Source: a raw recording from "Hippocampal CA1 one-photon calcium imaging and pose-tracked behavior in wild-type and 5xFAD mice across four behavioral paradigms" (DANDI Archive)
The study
A collection of 201 sessions from 47 mice, made for asking how CA1 cells represent place, movement, objects and context across days, genotypes and treatments (saline or the NMDA-receptor blocker MK-801).

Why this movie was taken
It is one of many routine recordings, not chosen for what it shows. A freely moving wild-type female, 11 months old, is back in a chamber she explored 14 days earlier and where, 7 days earlier, she got a footshock followed by MK-801 (0.3 mg/kg i.p.). No shock or injection today. Dorsal CA1 is seen through a GRIN lens; viral GCaMP6s brightens as calcium rises in active neurons. Left: fluorescence, fixed contrast. Right: local dF/F above each pixel's 30th percentile in the clip, diffuse background subtracted, black 0 to white +47.8%; field-wide changes show only on the left. Pixels 2.5 µm. The 178 frames span 0-59.43 s (about 0.34 s apart), from 172 s into the 5-min session; each averages 10 raw frames, so fast events are blurred. Rigid motion correction; no bleaching correction. Scored freezing (s): 0.0-3.6, 4.3-9.7, 11.0-12.1, 12.4-17.5, 18.2-21.7, 23.3-28.8, 29.6-32.4, 33.0-36.4, 37.4-38.5, 39.3-46.2, 46.9-50.5, 51.4-56.7, 57.2-59.4.

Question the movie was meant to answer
Which CA1 cells change in calcium signal during the memory test, when, and does this bear any relation to freezing or movement?

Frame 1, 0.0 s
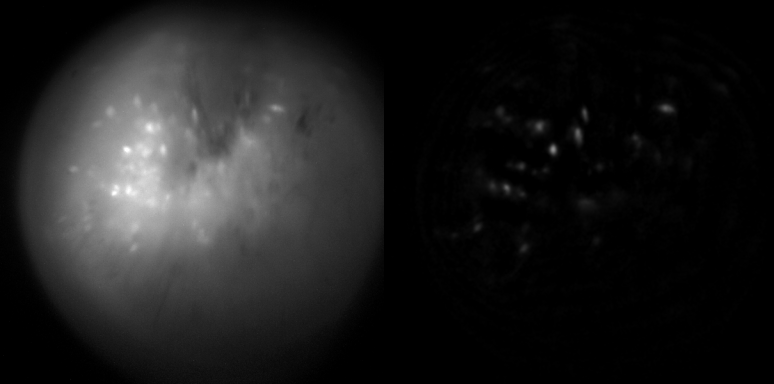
Dorsal CA1 is a thin sheet of mostly pyramidal neurons, seen here from above, with scattered interneurons among them. It combines input from CA3 and entorhinal cortex, and in other work sparse, changing subsets of its cells represent place and context. When a cell fires a burst, calcium enters through voltage-gated channels and binds GCaMP6s. The indicator brightens quickly and fades over a second or more, so it reports recent bursts rather than single spikes. Today's session asks which cells become active when the mouse re-enters the chamber where she was shocked, and whether their activity follows her freezing. MK-801 came after the shock, so it could have affected consolidation of the memory, not its initial acquisition.

The clip opens within a scored freezing bout, yet CA1 is not silent. Perhaps fifteen to twenty compact spots, probably somata, stand above their own baselines, the strongest beside the dark shadow that is probably a blood vessel. Most of the field stays near baseline, so activity is sparse and spread across the sheet. Several cells that look bright in raw fluorescence show little dF/F, which suggests strong expression or steady calcium instead of a new transient. Some signals may be decaying from bursts before the clip, and one frame cannot link any of them to freezing.

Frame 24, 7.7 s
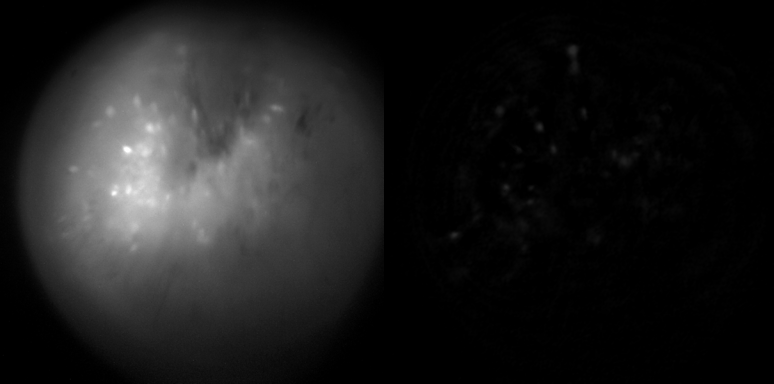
The cells active at the start are falling silent and a few others take their place, so CA1's active subset turns over within seconds while the mouse mostly freezes. The strongest cells beside the vessel shadow lose about half or more of their dF/F by 2.7 s, as expected for GCaMP6s as calcium is cleared after a burst. From 0.3 to 2.0 s a few other cells flare in turn and fade, and at 3.0-3.4 s a vessel-side neuron, quiet until then, starts a modest transient. All begin inside the first freezing bout, so immobility does not stop new bursts.

By 5.0 s a new signal stands out at the upper edge of the shadow. It appears as a spot with a short extension, perhaps a soma and its process or two neighbouring cells. It peaks near 5.4 s and has roughly halved by 7.7 s. Its rise, after 4.0 s, follows the brief break in freezing (3.6-4.3 s), but a single coincidence cannot show that movement drove it. The diffuse raw glow rises about 8% during that break, from 3.7 s, stays high to about 6.4 s and then recedes. It may come from neuropil or out-of-focus cells, though slight axial shift or blood-flow changes could do the same.

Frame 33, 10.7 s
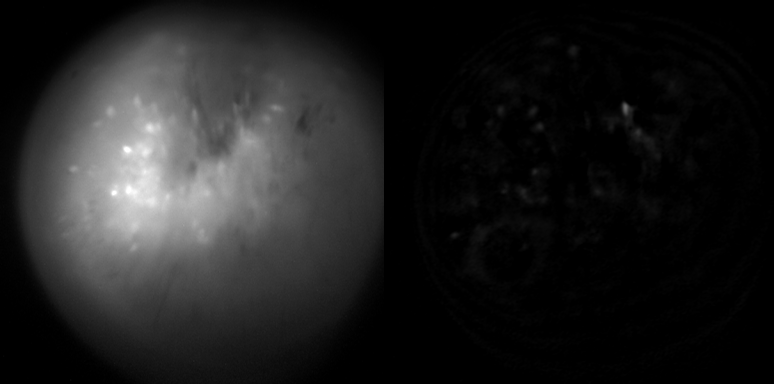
CA1's active subset turns over again as the mouse comes out of freezing at 9.7 s, but the first new activity precedes that moment. One compact cell at the upper end of the cell-rich area, beside a neighbour that was already active, switches on at 9.4 s, while she is still scored as freezing and the diffuse glow is still flat. It peaks at 9.7 s and is already weaker at 10.7 s, so the scored movement onset is unlikely to have triggered it. The signal at the shadow's upper edge stays weak, in line with slow calcium clearance after its earlier burst.

Once she is moving, the raw glow strengthens by about 16% through 10.7 s, over most of the field and not only where cells are dense, perhaps from rising input activity in the neuropil, although blood flow or a slight focus change could also brighten the whole field. A bright, elongated dF/F signal also appears at the opposite flank of the shadow at 10.7 s. It is probably a newly active cell: faint rings and lens-edge arcs appear in dF/F at the same time, but they go with the field-wide brightening, and any sideways tissue shift is under half a micron. Whether the signal decays like a GCaMP6s transient will help confirm this.

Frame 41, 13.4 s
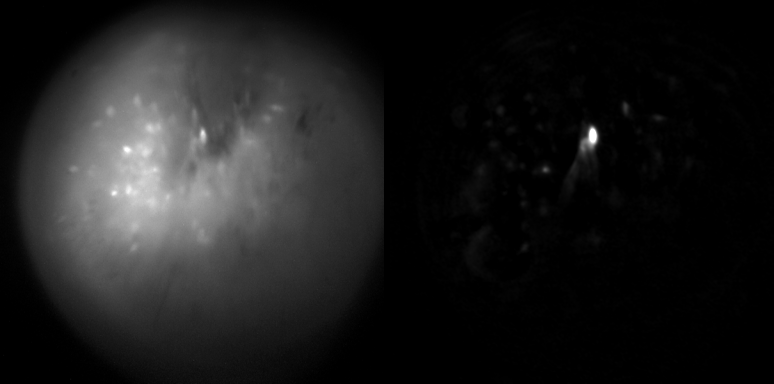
One CA1 neuron beside the vessel shadow produces the strongest calcium rise so far, early in the freezing bout that begins at 12.4 s. It lies where a vessel-side neuron brightened weakly at 3.0-3.4 s, so it is probably the same cell. Its soma is quiet at 12.4 s, clearly active at 13.1 s and at the top of the dF/F scale by 13.4 s, when it also stands out in raw fluorescence. Diverging streaks brighten with it and lengthen away from the soma. They are probably its dendrites, filled with calcium as a strong burst spreads back into them, though light scattered along the vessel could add to the fan. The onset follows a brief movement at 12.1-12.4 s, so one event cannot separate stopping from freezing itself.

Across the shadow, the elongated signal peaks near 11.1 s and then halves in about two seconds. That favours a real GCaMP6s transient over tissue shift. Several small cells in the cell-rich area also take brief turns, one of them bursting at 12.4-12.8 s, just as she refreezes. The diffuse glow peaks at 11.8 s, about two seconds after movement began, and recedes through 13.4 s, so it lags movement and does not simply switch off with each scored freeze.

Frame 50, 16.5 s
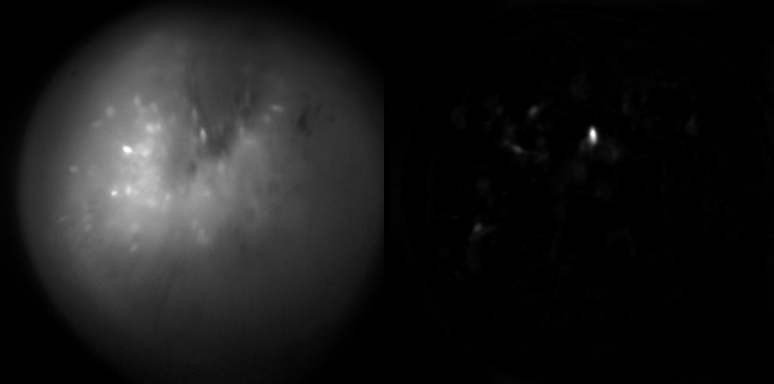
The strongly active neuron beside the vessel shadow is recovering slowly while the mouse stays frozen. Its soma dims and its bright core narrows from 13.4 to 16.5 s, yet it remains the strongest dF/F signal, fitting slow GCaMP6s decay after a large burst, perhaps prolonged by further spikes. The streaks leading away from it fade sooner and are nearly gone by 16.5 s. Thin dendrites often clear calcium faster than somata, which would explain this, but the weaker fan would also drop out of view first, and the clipped soma prevents a fair comparison, so scattered light remains possible.

Meanwhile, several sites in the cell-rich area brighten by 16.1-16.5 s, including the compact upper cell and a thin, linear signal beside the brightest raw soma. These are probably newly active cells or processes. The linear signal builds over about two seconds, and the residual sideways shift is far too small to create it. A small patch farther out has persisted since about 14.1 s. CA1's active subset therefore changes again within one unbroken freezing bout, so immobility alone does not specify which cells are active.

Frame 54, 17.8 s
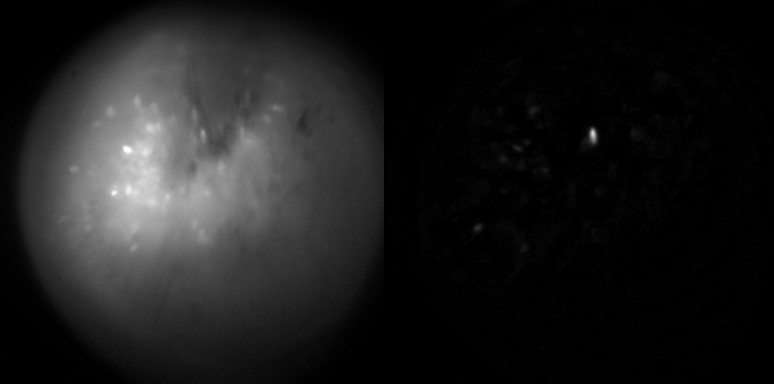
CA1 changes little while the mouse stays still, then its activity pattern shifts as she breaks freezing at 17.5 s. Until then, the neuron beside the vessel shadow keeps clearing calcium. It remains the strongest dF/F signal through 17.8 s, more than four seconds after its peak, with only a faint trace of the fan beside it. This slow tail fits a large calcium load, possibly prolonged by extra spikes.

At 17.8 s, the cell-rich area shows a scatter of small, weak dF/F spots, and the raw glow brightens across the field, as it did when she began moving at 9.7 s. More cells and neuropil may be receiving input as movement starts, which strengthens the link between glow and movement. Fine texture and lens-edge arcs appear in the same frame. They follow the field-wide brightening and not sideways tissue shift, which stays under half a micron, so uneven brightening or a slight focus change could produce some of the spots. The linear signal beside the brightest raw soma weakens, and the curved haze by the outer patch disappears, leaving a compact spot, probably a cell.

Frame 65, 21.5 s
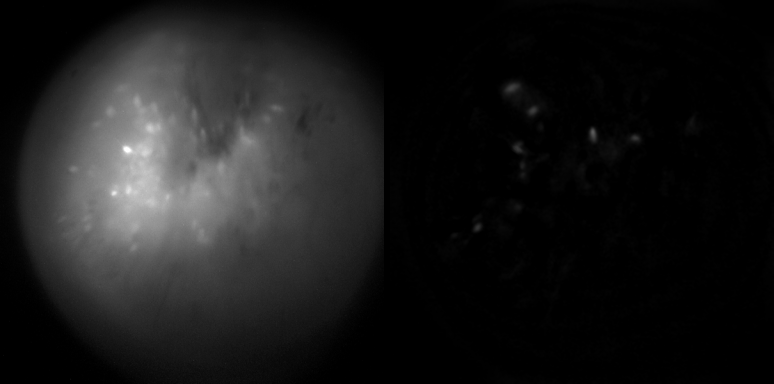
CA1 hands activity to new cells as the mouse settles back into freezing at 18.2 s. The compact cell at the upper end of the cell-rich area, weak at best at 17.8 s, is clearly active by 18.5 s, peaks by 18.8 s, stays strong through 19.1-19.5 s and then fades. Its burst probably began around the move-to-freeze transition, but the binned frames and indicator rise time cannot place it on one side.

Diffuse patches in the cell-rich area and below the shadow's tip also peak near 18.8-19.5 s, possibly neuropil or deeper cells. The raw glow peaks at 18.1 s, about half a second after movement began, and recedes gradually until 21.5 s. As after the 9.7 s movement, the glow outlasts movement, so it is probably a lagging response.

Deeper into the freeze, a short string of cells beside the shadow appears from 20.1 s, and a broader signal arises above the fading cell from 21.2 s. These later starts need no scored movement. The strong vessel-side neuron is still dimming about eight seconds after its peak. Its brightness halves in about 3.4 s and falls smoothly without a second rise, so slow clearance of a large calcium load is enough to explain the tail, though low-rate spiking could add to it.

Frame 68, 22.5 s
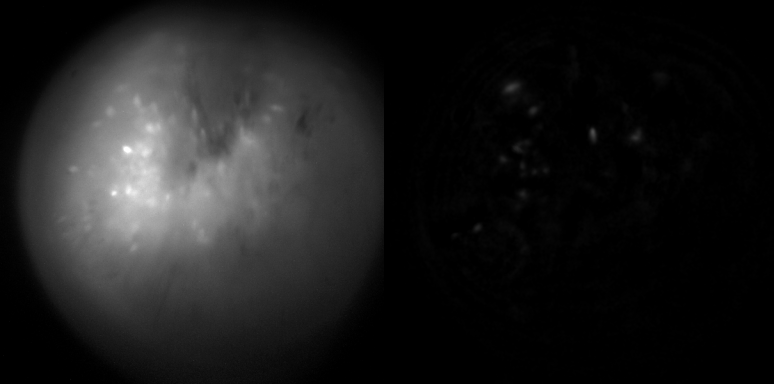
CA1 mostly carries over the cells that were active at the end of the freeze, while a weaker pattern joins them after the mouse starts moving at 21.7 s. The broad signal at the upper end of the cell-rich area crests at 21.8 s and then begins to dim, while the compact cell below it and the outer cell fade throughout, fitting calcium clearance without another large burst. The vessel-side neuron dims only a little, still elevated about nine seconds after its peak.

By 22.2-22.5 s the string beside the shadow breaks into a wider scatter of small, faint spots, and a signal across the shadow broadens. The raw glow also rises, by about 9%. This resembles the movement onsets at 9.7 and 17.5 s, so broader input to cells and neuropil is possible. Lens-edge arcs return too, but they follow the glow and sideways shift remains negligible. A slight focus change or a blood-flow change would still recur with movement. Repetition strengthens the association with movement without showing that the spots are neuronal firing.

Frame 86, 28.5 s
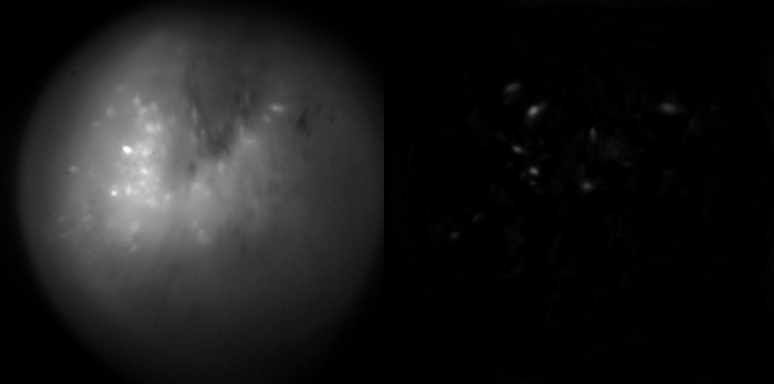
CA1 recruits cells one after another as the mouse settles into the freeze that starts at 23.3 s, so immobility again accompanies active turnover. A compact soma in the lower cell-rich area, absent at 22.5 s, is bright in both raw fluorescence and dF/F by 23.5 s, around the move-to-freeze transition, then fades over several seconds. A close neighbour above it brightens by 25.5 s, the linear signal beside the brightest raw soma builds from 24.8 s to a peak near 26.9 s, and a cell on the far flank of the shadow is strong by 26.9 s. At 28.2-28.5 s, a signal stands out below the shadow's tip.

Some cells repeat. The compact upper cell rises again from 23.8 s, peaks at 24.5 s, decays, and rises once more by 28.5 s; the broad signal above it also returns by 27.2 s. These probably reflect renewed bursts driven by changing input, without scored movement.

The vessel-side neuron is finally much weaker. The raw glow again outlasts movement, peaking at 23.2 s before receding. The faint scatter and the lens-edge arcs largely disappear with it, so part of the scatter probably belongs to the same field-wide brightening.

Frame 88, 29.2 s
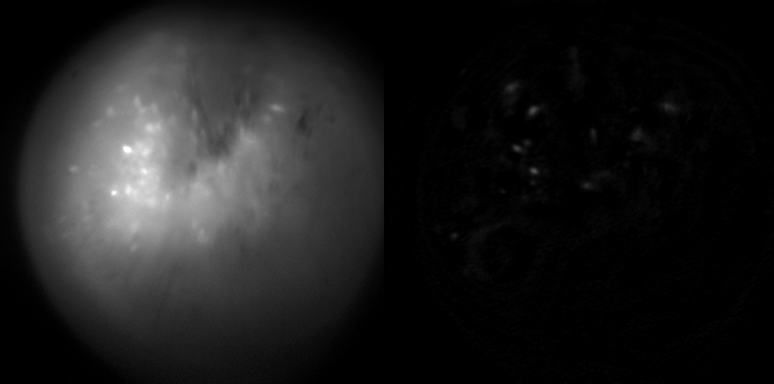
CA1 repeats the pattern seen at earlier movement onsets as the mouse breaks her freeze at 28.8 s: several of its active cells weaken while faint, widespread signals appear. The compact upper cell, the cell on the far flank of the shadow and the signal below the shadow's tip dim by 29.2 s. This is probably calcium clearance, although rising diffuse background could also lower their local contrast. The broad signal above the upper cell and the upper of the neighbouring cells in the lower cell-rich area hold up better.

The raw glow brightens across the field, so input to neuropil may be increasing with movement. The new faint signals include a streak where the vessel shadow's upper edge brightened at 5.0 s, and curved texture away from the active somata, with lens-edge arcs returning alongside them. Sideways tissue shift is negligible, so uneven field-wide brightening, altered vessel shading or a slight focus change is likelier, and the layout does not suggest a wave of firing. A compact patch on the shadow's far flank is a better candidate for a newly active cell, but it needs a GCaMP6s-like decay to confirm it.

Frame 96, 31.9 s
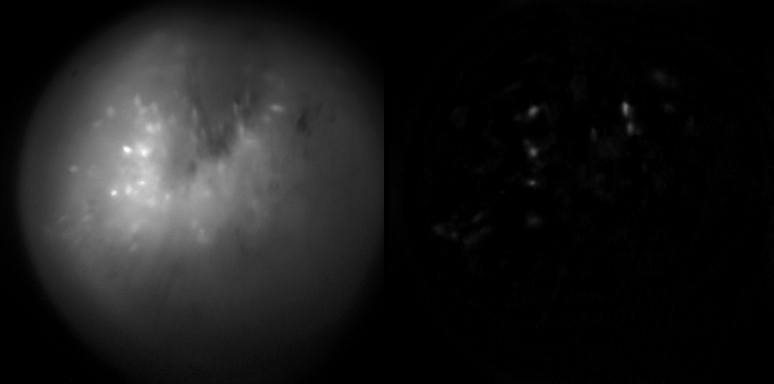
CA1 passes activity to other cells as the mouse settles into the freeze that starts at 29.6 s, first across the vessel shadow and then in the cell-rich area. On the far flank, a compact signal emerges around the move-to-freeze transition, is strong by 29.9 s and is dimming by 31.9 s. It sits at the brightest part of the elongated signal that arose at 10.7 s, so it is probably the same neuron bursting again. A partner just below it becomes clear at 30.9 s. They could be two neighbouring neurons or a soma and its process, but the later rise of the lower one favours separate cells.

Later in the same freeze, the compact upper cell, weak by 30.6 s, rises again at 31.2 s, its third rise since 24.5 s. By 31.9 s a neuron in the cell-rich area near the brightest raw soma brightens abruptly in raw fluorescence and dF/F, so it probably fired a burst well after movement stopped. Elongated signals also strengthen in an outer group.

The patch proposed as a new cell at 29.2 s fades early. The glow, shadow streak and lens-edge arcs recede too, supporting a shared movement-linked background change.

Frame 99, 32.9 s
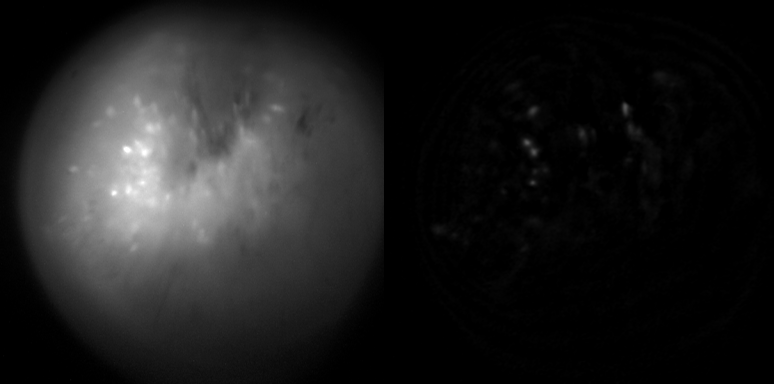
CA1 adds active sites in two places as the mouse briefly breaks her freeze at 32.4 s. The cell that brightened at 31.9 s stays active, while a faint trace just above it strengthens by 32.6 s and forms a distinct second spot by 32.9 s, with extra brightness in raw fluorescence too. It is probably a neighbouring neuron or a process of the same cell. Because the trace was already faintly present during the freeze, movement may have accompanied its rise without starting it.

The compact upper cell and the elongated outer signals weaken, consistent with calcium clearance. On the far flank, the upper cell persists while the lower one blurs into a broader streak.

The raw glow, lens-edge arcs and faint scatter return with movement, as before. Paired streaks stand beside the vessel shadow at 32.9 s. The fainter is the fading neuron that burst at 13.4 s. The other, about 30 µm away and dark until now, reaches about 6% dF/F. Sideways shift would add about 1% at most here, so it is probably a second neuron starting to burst around the move-to-freeze transition.

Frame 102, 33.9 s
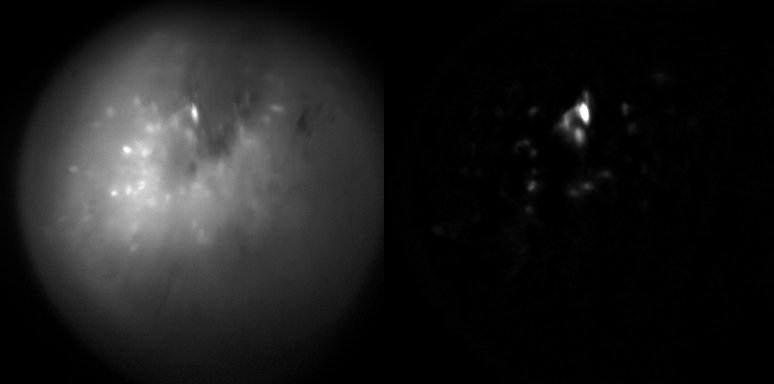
CA1 produces another very strong burst beside the vessel shadow just after the mouse refreezes at 33.0 s, and the activity starts in a lower cell before an upper one. The lower spot, first visible at 32.9 s, is clear at 33.2 s. By 33.6 s, about half a second into the freeze, the upper soma has overtaken it, and by 33.9 s that soma is far above the top of the dF/F scale and bright in raw fluorescence, while the lower spot levels off. Their different time courses favour two neurons.

A fan of streaks brightens with the upper soma, probably its dendrites. This resembles the 13.4 s event in form, but neither soma is the one that burst then: that neuron lies about 59 µm from the upper soma and about 30 µm from the lower, and is near baseline now. So two different vessel-side neurons have each produced a large burst early in a freeze, which remains only suggestive. The lens-edge arcs fade as the signals grow, which argues against a background change.

Three weaker sites below the shadow's tip also appear by 33.6 s and persist, while earlier active cells mostly dim.

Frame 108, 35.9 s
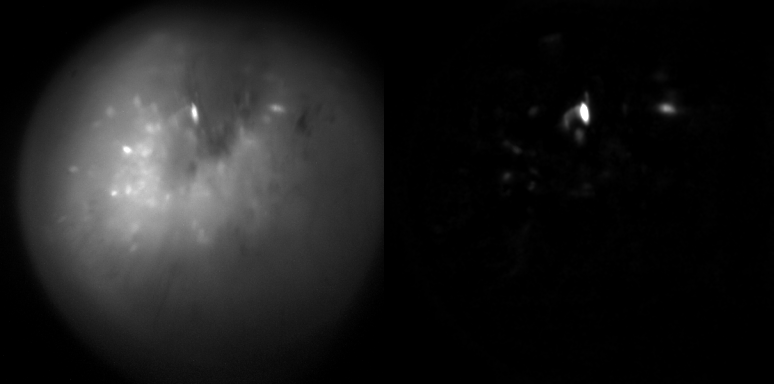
CA1 adds one strong new burst during unbroken freezing while most other active cells clear calcium. A neuron on the far flank, well out from the vessel shadow, is silent at 33.9 s, clearly active by 34.2 s and strongest around 34.6-35.3 s. It is only slightly dimmer at 35.9 s and stands out in raw fluorescence too. This abrupt rise and slow fall is what GCaMP6s gives after a burst, and it starts over a second into the freeze, without scored movement.

The vessel-side soma stays at the top of the scale, so its decay is hidden, whereas its fan and the lower spot weaken steadily. The fan narrows to a curved band joined to the soma, which suits a dendrite better than scattered light, though neither is excluded. The three sites below the shadow's tip fade within about two seconds, and a small cell in the cell-rich area appears by 35.3 s, so turnover continues on a smaller scale.

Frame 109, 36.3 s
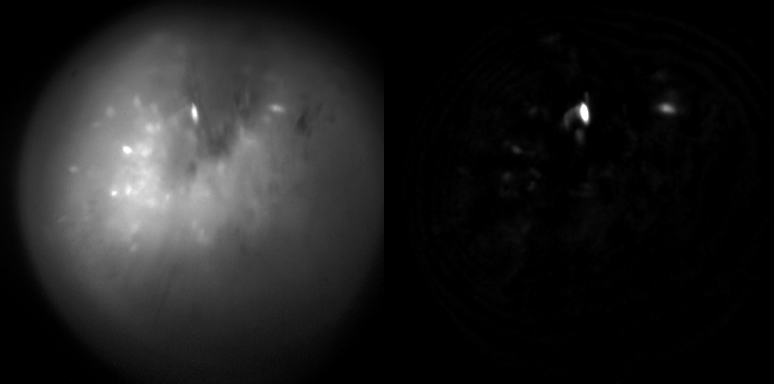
CA1 recruits no clear new cell here. The earlier bursts keep fading while the diffuse background rises, right at the end of the freeze (36.4 s). The upper vessel-side soma remains at the top of the dF/F scale, but its bright core narrows slightly, and the curved band joined to it and the lower spot dim a little. The far-flank neuron also weakens slightly. All of this fits continuing calcium clearance, though a rising background would lower their local contrast too.

The raw glow strengthens by about a tenth over the whole field within this one frame, as faint scatter and lens-edge arcs return. This combination has accompanied earlier breaks in freezing. Increased neuropil input, blood flow or a slight focus change could explain it, but sideways tissue shift is too small. The frame averages about a third of a second and falls almost on the scored boundary, so it cannot show whether the glow rises before movement or with it.

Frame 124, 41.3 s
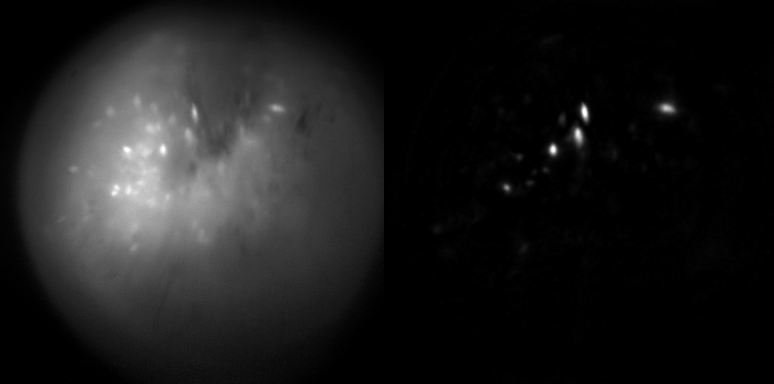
CA1 recruits a new group of cells around two short movements, then another neuron bursts during renewed freezing. Two compact cells, one between the vessel shadow and the cell-rich area and the other farther into that area, begin to brighten at 36.9 s, within the movement of 36.4-37.4 s, and are very bright by 37.6 s. Their bursts therefore start before she refreezes at 37.4 s and grow across that transition. The first has a faint tail, probably a process, that is gone by 38.9 s, while a string of weak spots, probably small cells or processes, appears between the two. The far-flank neuron also re-brightens sharply at 38.3 s, right at the end of the short freeze, suggesting a second burst.

By 41.0-41.3 s, about two seconds into the next freeze, the lower vessel-side cell rises sharply while the upper soma keeps dimming, which strongly supports two neurons. A faint spot appears with it near the far end of the earlier curved band, so part of that band may belong to another cell rather than the upper soma's dendrite. The raw glow again outlasts movement, receding by 41.3 s.

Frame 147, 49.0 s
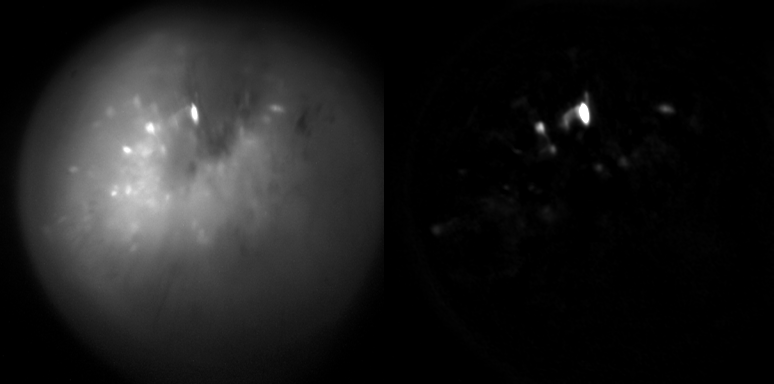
CA1 mostly clears calcium through the long freeze, then one neuron bursts strongly just after the next brief movement. From 41.3 to 45.7 s both vessel-side cells, the compact cell nearest them and the far-flank neuron fade together, with only weak, passing patches elsewhere. The upper vessel-side soma is still fading through the movement of 46.2-46.9 s, then jumps at 47.0 s and is back at the top of the dF/F scale by 47.3 s, bright in raw fluorescence too. So the signal rises as she refreezes, though the first spikes could be slightly earlier. This is its second large burst, and both began within about half a second of refreezing, which is suggestive but still only two events.

The fan and curved band return with this soma while the lower cell stays weak and then disappears, so most of that band probably is the upper neuron's dendrite.

A signal below the shadow's tip appears with the upper soma at 47.0 s and weakens as a neighbour strengthens. Well into the freeze, by 49.0 s, a cell-rich-area neuron brightens abruptly, with a thin line, probably a process, running toward the fading compact cell.

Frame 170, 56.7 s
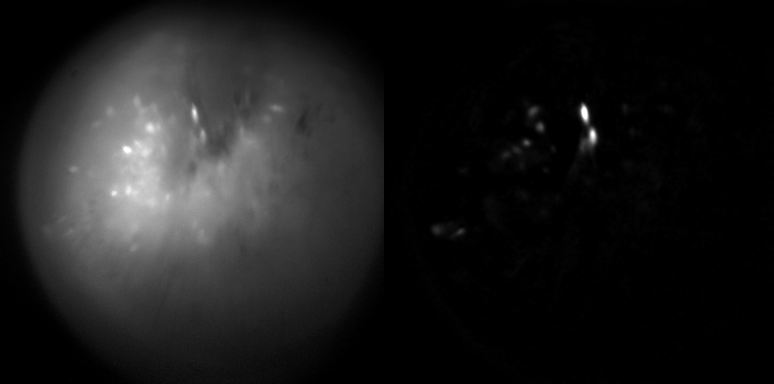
CA1 shifts activity from the upper vessel-side neuron to the lower-right one during the freeze that starts at 51.4 s. The upper soma's bright core narrows slowly after its burst, while its curved band is nearly gone by 53.1 s, again suggesting faster clearance in a thin dendrite. The lower-right soma, silent until 55.1 s, is strong at 55.4 s, at the top of the scale by 55.7 s and only slightly dimmer at 56.7 s. It starts nearly four seconds into the freeze, so a recent stop is not needed to drive it.

This soma lies within a micron or so of the one that burst at 13.4 s, and the same streaks fan away below the shadow with it while the upper one dims. They are probably its dendrites, and their return in the same shape makes chance scatter less likely. The upper neuron has its own curved band.

Around the movement at 50.5-51.4 s, a cell-rich-area neuron and one across the shadow also switch on. The first re-brightens at 54.1 s and the second fades. Later, the compact upper cell and the outer group become active without scored movement.

